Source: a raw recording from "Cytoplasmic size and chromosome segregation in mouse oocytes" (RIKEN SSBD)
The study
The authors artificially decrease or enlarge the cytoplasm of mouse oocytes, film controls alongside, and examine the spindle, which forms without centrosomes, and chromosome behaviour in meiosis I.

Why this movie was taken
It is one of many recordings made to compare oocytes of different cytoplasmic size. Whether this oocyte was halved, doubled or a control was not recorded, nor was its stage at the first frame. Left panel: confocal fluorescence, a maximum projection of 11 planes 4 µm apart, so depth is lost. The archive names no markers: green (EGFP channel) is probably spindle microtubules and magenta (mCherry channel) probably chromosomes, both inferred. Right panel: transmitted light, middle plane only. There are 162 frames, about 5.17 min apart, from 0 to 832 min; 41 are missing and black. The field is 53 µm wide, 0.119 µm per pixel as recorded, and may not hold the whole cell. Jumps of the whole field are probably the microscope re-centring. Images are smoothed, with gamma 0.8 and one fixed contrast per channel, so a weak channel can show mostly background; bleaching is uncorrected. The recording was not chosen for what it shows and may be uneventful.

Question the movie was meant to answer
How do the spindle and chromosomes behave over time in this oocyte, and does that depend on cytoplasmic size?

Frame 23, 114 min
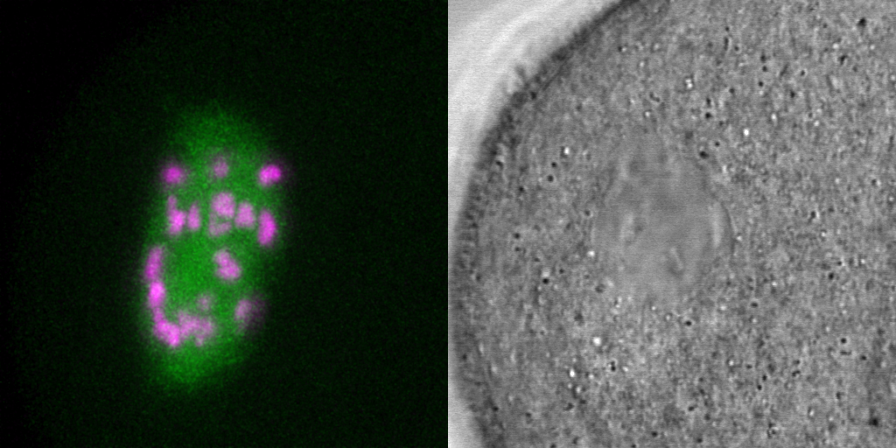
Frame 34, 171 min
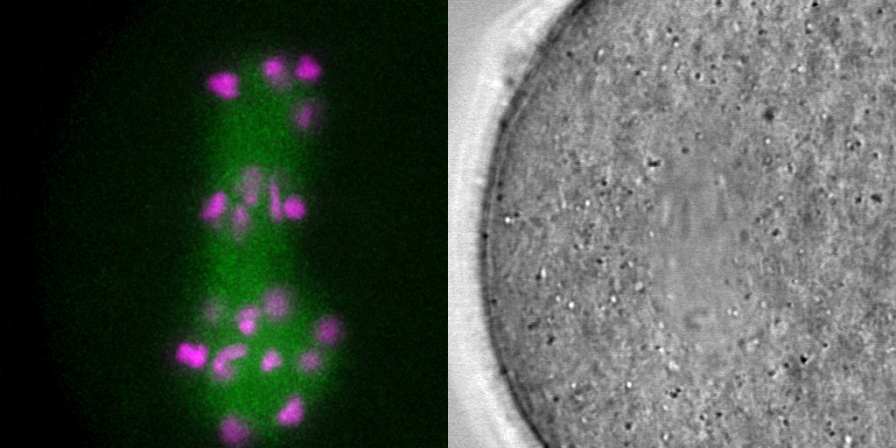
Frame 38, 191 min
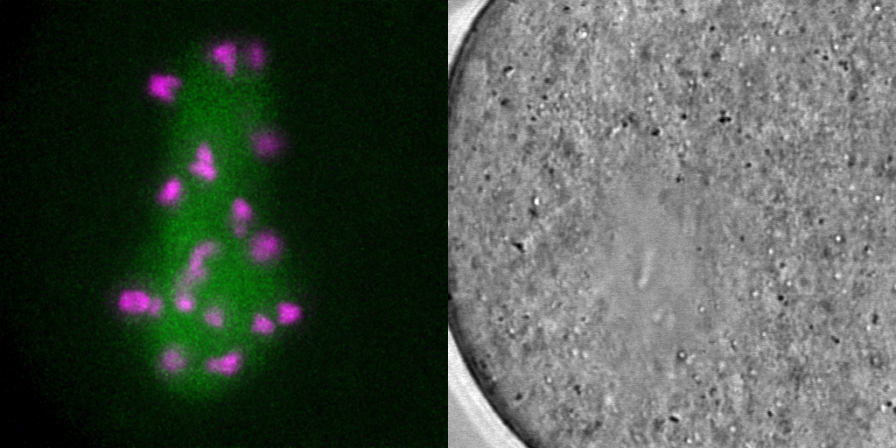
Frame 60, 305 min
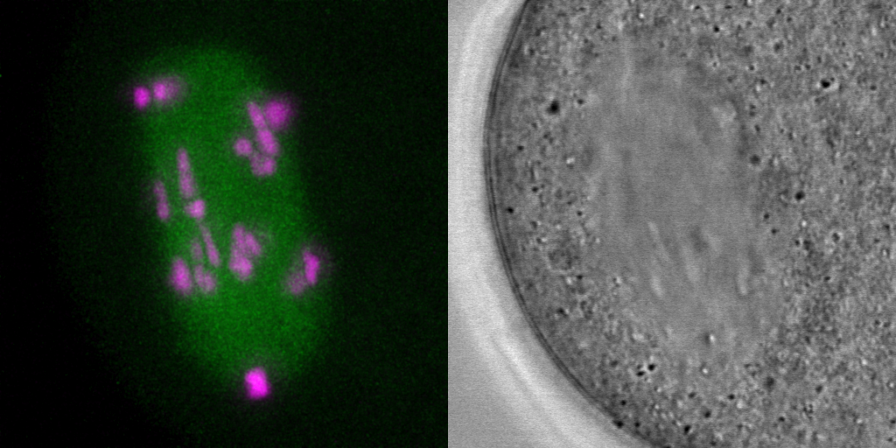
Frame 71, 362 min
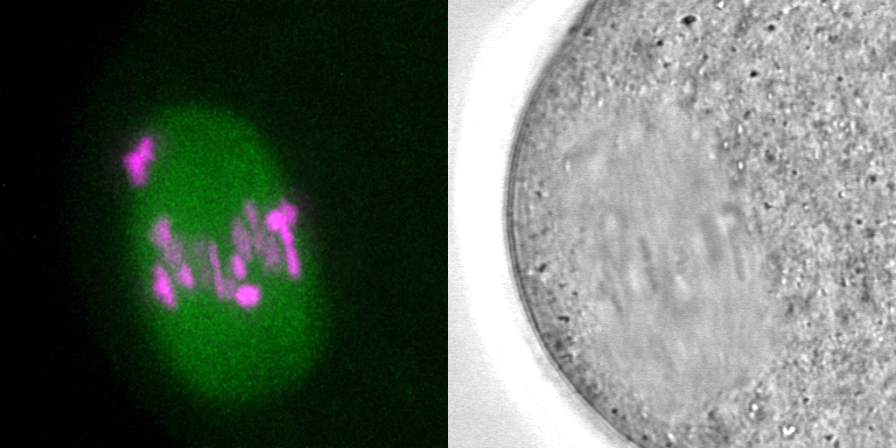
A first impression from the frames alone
The spindle overshoots to about 50 µm, collapses to a stub near 30 µm, then re-extends before any plate forms. Seen: the microtubule mass lengthens to about 50 µm at 150-155 min, shortens to about 30 × 17 µm at 238 min and returns to about 41 × 16 µm by 263 min. Known: mouse meiosis I spindles usually lengthen gradually to a shorter steady state. Inference: outward sliding and inward or depolymerizing forces may be coupled with a delay, giving a damped oscillation in length. Tilt could exaggerate the shortening, but does not by itself explain why the mass widens.

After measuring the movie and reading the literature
Over-long egg spindle shrinks, then re-extends
In one of four mouse egg cells filmed, the chromosome-separating spindle grew very long and club-shaped, shrank while its thin arm disappeared from view and its thick end widened, and then lengthened again on a shifted axis before the chromosomes lined up.

Not tested: no z-stack, pole label or safe chromosome track was available, so the cause of this event stays open. The claim concerns one oocyte of four.

In that oocyte the meiosis I spindle stretched to 49.8 µm (149 min), shrank to 29.2 µm (237 min) and returned to about 40 µm (263-284 min) before a plate formed. The order survives three thresholds. The short body is wider than the first reader stated, median 19 and maximum about 22 µm.

Could the maximum projection have produced this? Rigid tilt was tested with the transmitted image, which is one plane where the spindle excludes granules. Simulated with the same measure, a 40 µm spindle tilted to look 29 µm long would be clear along 0.68-0.79 of its projected length. The shortest frame gives 0.93 and the next 0.87-0.91, like the later spindle. Rigid tilt alone therefore fails there. Against this, frame 50, during re-extension, gives 0.71-0.85, and frames 44-46 give 0.80-0.90, so tilt may contribute on either side. The long-phase values depend on threshold. Projection could still hide an arm that swung over the lobe: projected area and summed green both dip by about 15%, as overlap would cause.

The shape change favours reorganisation over oscillation. The long object is a club, a bright lobe with a dimmer narrow arm. As it shortens, narrow sections fall from 403 to 65 µm² and wide sections grow from 149 to 444 µm², reaching 556 on re-extension, while the axis turns by about 30° and back. A hidden arm does not predict that widening, nor its failure to re-emerge. My reading, at about 0.62, is an unstable spindle that lost an arm, probably by absorption, and became bipolar afresh. Three poles and absorption are inference. A top chromosome that seems to stay apical counts somewhat against a wholly new pole. Damped oscillation rests on one cycle and is not supported.

Of three other movies, none shows the full sequence; two overshoot to 33-36 µm and shorten, one does not.

The nearest paper opened, PMC7253481, reports multiple attempts at a stable bipolar spindle over 3.4 ± 1.3 h in control mouse oocytes, matching the timing. HSET overexpression gives spindles up to 54 µm that then shorten (PMC5797964). What is left as new is descriptive detail from one cell. The source paper was unreadable beyond its abstract, and this oocyte's size class is unknown. The original stack would decide between absorption and a hidden arm.

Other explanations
1) Rigid tilt of a constant-length spindle. FOR: projection data; frame 50 (0.71-0.85) and partly 44-46 (0.80-0.90). AGAINST: frames 47-48 (0.87-0.93) against 0.68-0.79 simulated for widths of 18-22 µm; median width rises from 12 to 19 µm. About 0.06.
2) The arm swings out of plane over or under the lobe, hidden by the maximum projection. FOR: the arm lies off the mid-plane at frames 36-42; projected area and summed green dip. AGAINST: wide-section area nearly triples from frame 30 to frame 47, which a swinging arm does not predict; no narrow arm re-emerges; an apical chromosome stays bright (near saturation, so weak). Not excluded without the stack. About 0.17.
3) Damped oscillation of one spindle's length from delayed force coupling. FOR: the long-short-long-shorter trace. AGAINST: one cycle only, in 1 of 4 oocytes; the two long states differ in shape and width (12 against 18 µm median). About 0.08.
4) Reporter overexpression or culture exaggerating length. FOR: early over-length in 3 of 4 movies. AGAINST: does not explain arm loss. Unmeasured. About 0.07 as main cause; may contribute.

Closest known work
Nearest: PMC7253481 (opened). Control mouse meiosis I oocytes make 'multiple attempts to reorganize an apolar or multipolar microtubule mass into a stable bipolar-shaped spindle (3.4 ± 1.3 h)', and stable means bipolar for at least 1 h with 'no collapse'. Same: species, stage, timing, instability. Left as new: the detail only, a 50 µm club that loses its arm, with lengths over time, in one oocyte.
PMC5797964 (opened): HSET overexpression gives spindles averaging 36 µm and up to 54 µm at 1.5 h, then progressive shortening. Same: early overshoot. Differs: induced; no re-extension in the passages read.
PMC12457643 (opened): controls elongate gradually; differs.
PMC12214816 (opened): stable kinetochore attachments prevent excessive elongation, citing Courtois 2021; related to overshoot only.
PMC11602750 (opened): a commentary saying mouse oocytes lack multipolar intermediates; this conflicts with PMC7253481.
PMC8024892 (Courtois 2021): requested, not available.

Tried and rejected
Oocyte diameter by circle fit: unstable for this movie; no size claim. Chromosome brightness as depth cue: near saturation, not decisive. Moment-ellipse length overestimates the bent club (58 against 49.8 µm); extent used instead. Earlier statement that volume rises throughout: withdrawn, small dips exist and projected area dips. Earlier analytic tilt expectation of 0.75: replaced by a simulation with the same measure and greater widths. Opened-lobe length is not monotonic and includes part of the neck, so width-classified area is used. Chromosome tracking for a rigid-body test: not run, missing frames make links unsafe.

